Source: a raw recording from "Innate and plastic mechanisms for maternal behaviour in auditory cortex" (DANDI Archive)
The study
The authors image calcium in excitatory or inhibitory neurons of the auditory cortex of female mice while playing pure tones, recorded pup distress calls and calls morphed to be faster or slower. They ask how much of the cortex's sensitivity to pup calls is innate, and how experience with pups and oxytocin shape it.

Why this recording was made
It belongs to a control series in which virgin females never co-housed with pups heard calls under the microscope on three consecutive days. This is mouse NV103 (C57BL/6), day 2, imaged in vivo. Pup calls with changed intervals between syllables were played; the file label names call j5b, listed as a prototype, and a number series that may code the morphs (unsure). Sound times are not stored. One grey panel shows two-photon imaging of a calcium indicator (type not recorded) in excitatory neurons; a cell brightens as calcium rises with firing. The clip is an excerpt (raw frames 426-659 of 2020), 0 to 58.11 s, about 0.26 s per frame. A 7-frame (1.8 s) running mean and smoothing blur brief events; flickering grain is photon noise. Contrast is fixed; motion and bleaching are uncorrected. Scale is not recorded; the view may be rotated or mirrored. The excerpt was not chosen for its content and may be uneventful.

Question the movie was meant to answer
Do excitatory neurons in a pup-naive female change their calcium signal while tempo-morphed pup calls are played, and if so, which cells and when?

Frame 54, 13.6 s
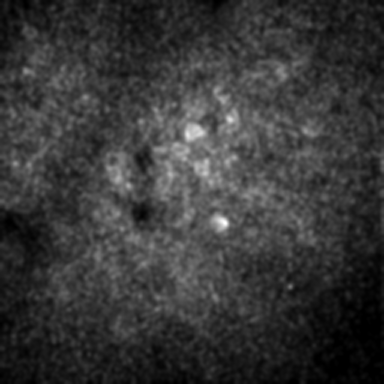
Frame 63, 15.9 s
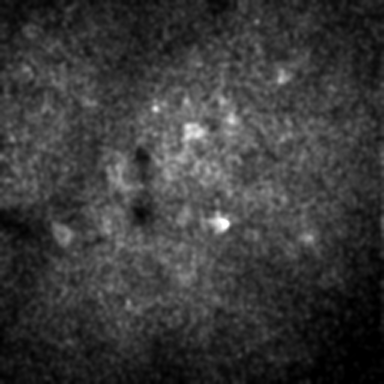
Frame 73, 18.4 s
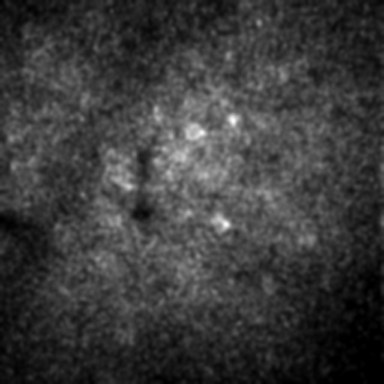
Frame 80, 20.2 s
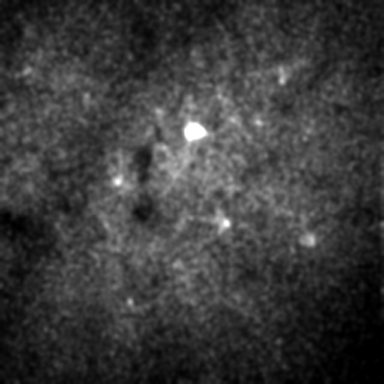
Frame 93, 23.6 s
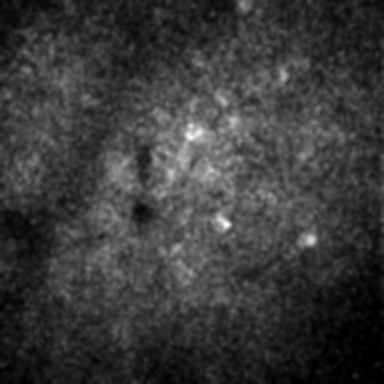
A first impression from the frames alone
The thrice-firing neuron may show weak earlier rises near 13 and 24 s, at the same ten-second spacing. Seen: a faint ring is visible at 13.1-13.6 s at the position where this soma later flares, and a faint patch is there at 23.6-24.8 s. These times extend the later series near 34, 44 and 54 s backward by two steps. The notes describe the cell as inseparable from neuropil before 33 s and count only three events. Inference: the cell may have responded on five successive cycles with changing size (faint, faint, large, large, smaller), as graded tuning to a stepped morph, or a changing brain state, could give. A depth shift was noted at 13.6 s and the early signals are near noise, so this is tentative.

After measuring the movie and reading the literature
A faint response before a neuron's big flares
A sound-area neuron that flares three times about ten seconds apart also brightened faintly at 13 seconds, two beats before the first flare, while its supposed rise at 24 seconds is too weak to tell from its other small fluctuations.

First, what could not be tested: sound times and morph order are not stored and the unsmoothed trace is not available, so no cause is shown. Of the two faint rises the first reader proposed, one stands.

The neuron flares three times, 40 frames apart. Running that clock backwards predicts rises at frames 50 (12.5 s) and 90 (22.8 s). At 13 s the soma brightens by 36 units, more than the same mask anywhere else in tissue of like brightness, and the added light fills the soma outline. The rise survives with no neuropil correction and with a different neuropil region. Neighbours do not rise together and sharpness is ordinary, so focus is not the cause.

The 24 s rise is different. It is 16 units, 7.7% of positions do as well, without neuropil correction it shrinks to 10, and an off-beat rise just before it is slightly larger. I would not count it. A further rise near 3 s is on the beat, but too few frames precede it.

Could processing have made this? The seven-frame mean spreads events over 1.8 s and turns noise into smooth bumps, which could make the 24 s bump. My nulls share that smoothing, and the 13 s rise exceeds them. Averaging cannot create a 40-frame period. Display clipping hides the true size of flares four and five. The excerpt shows only six cycles of a longer recording.

On day 3 the same soma flares near raw frames 521 and 601, the phase seen here. So 5 of 5 large events sit within about 2-3 frames of a multiple of 40, and file lengths fit 40-frame trials. A sound-locked, call-responsive cell is my inference. Against it, day 3 has nothing at three of six grid times, and a same-day movie shows no clear locking in six. The faint kind of response was not replicated in either. Faint rises also appear off the beat, at frames 158-168 here and at raw 571 and 626 on day 3, so even the 13 s rise may be spontaneous.

Graded tuning is untested. In blocks of ten, all six cycles would share one morph; in fixed rotation, cycles one and six would share one yet step 31 and 115. Ordinary trial-to-trial variability is simpler, and PMC12685297 describes it in mouse auditory cortex. What is left is one example in one pup-naive mouse. The source paper could not be opened. The stimulus log and the full trace would settle it.

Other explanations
1) Spontaneous small event that lands on the grid by chance: about 0.25 for 13 s, about 0.35 for 24 s; faint off-phase rises of +33 or more in this movie and on day 3 show that such events exist. 2) Photon or neuropil noise: about 0.1 for 13 s, about 0.3 for 24 s (0.3 of positions' worth of doubt comes from the weak unsubtracted step of +10.3 and r = 0.27). 3) Focus shift: about 0.05; other sites do not rise together. 4) Morph tuning as the cause of the different sizes: about 0.2, untested. If the five named values were blocked by ten, cycles at raw 440-640 would all carry one morph; in fixed rotation, cycles 1 and 6 would share one yet step +31 and +115. A shuffled order would allow tuning. 5) Trial-to-trial variability, adaptation or brain state: about 0.65 as the cause of the sizes, also untested as to which. 6) Intrinsic ten-second rhythm: about 0.05; the shared phase with day 3 argues against it.

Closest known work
Nearest opened: PMC12685297 (passages read): repeated presentation of the same sound activates differing ensembles in mouse auditory cortex with high trial-by-trial variability. Same: uneven responses of single cells to repeats. Differs: tones, not pup calls. Left as new: only one naive-female cell with one faint and several large events on a trial grid, an example and not a new principle. PMC11538960 (passages read): two-photon responses to vocal syllables; uses a ten-repetition responsiveness test it attributes to Schiavo et al. 2020; young mice, adult male calls. PMC13321355 (passages read): pup-call c-Fos in naive and experienced females; no single trials. PMC8387235 (opened, no matching passages). PMC7677212 (source; could not be opened).

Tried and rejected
Tests that could not be run: alignment to sound times, size against morph order, unsmoothed raw trace, and the other roughly 1,790 frames of this recording. Run with an unfavourable result: off-phase search with narrower exclusions (frame 83 beats frame 90), the unsubtracted trace at 24 s, phase scans on day 3 and in rec_15980661, and single-transient fits in rec_15980661, whose onsets scatter (88, 124, 156, 198.5, 238.5, 274). Phase of all detected onsets: no common phase in this movie (n = 8, R = 0.14), though the detector missed visible events. Sweep movie p = 0.036, uncorrected over five movies with onsets. Inverting the running mean rings and was used only as a check. Focus or drift rejected.

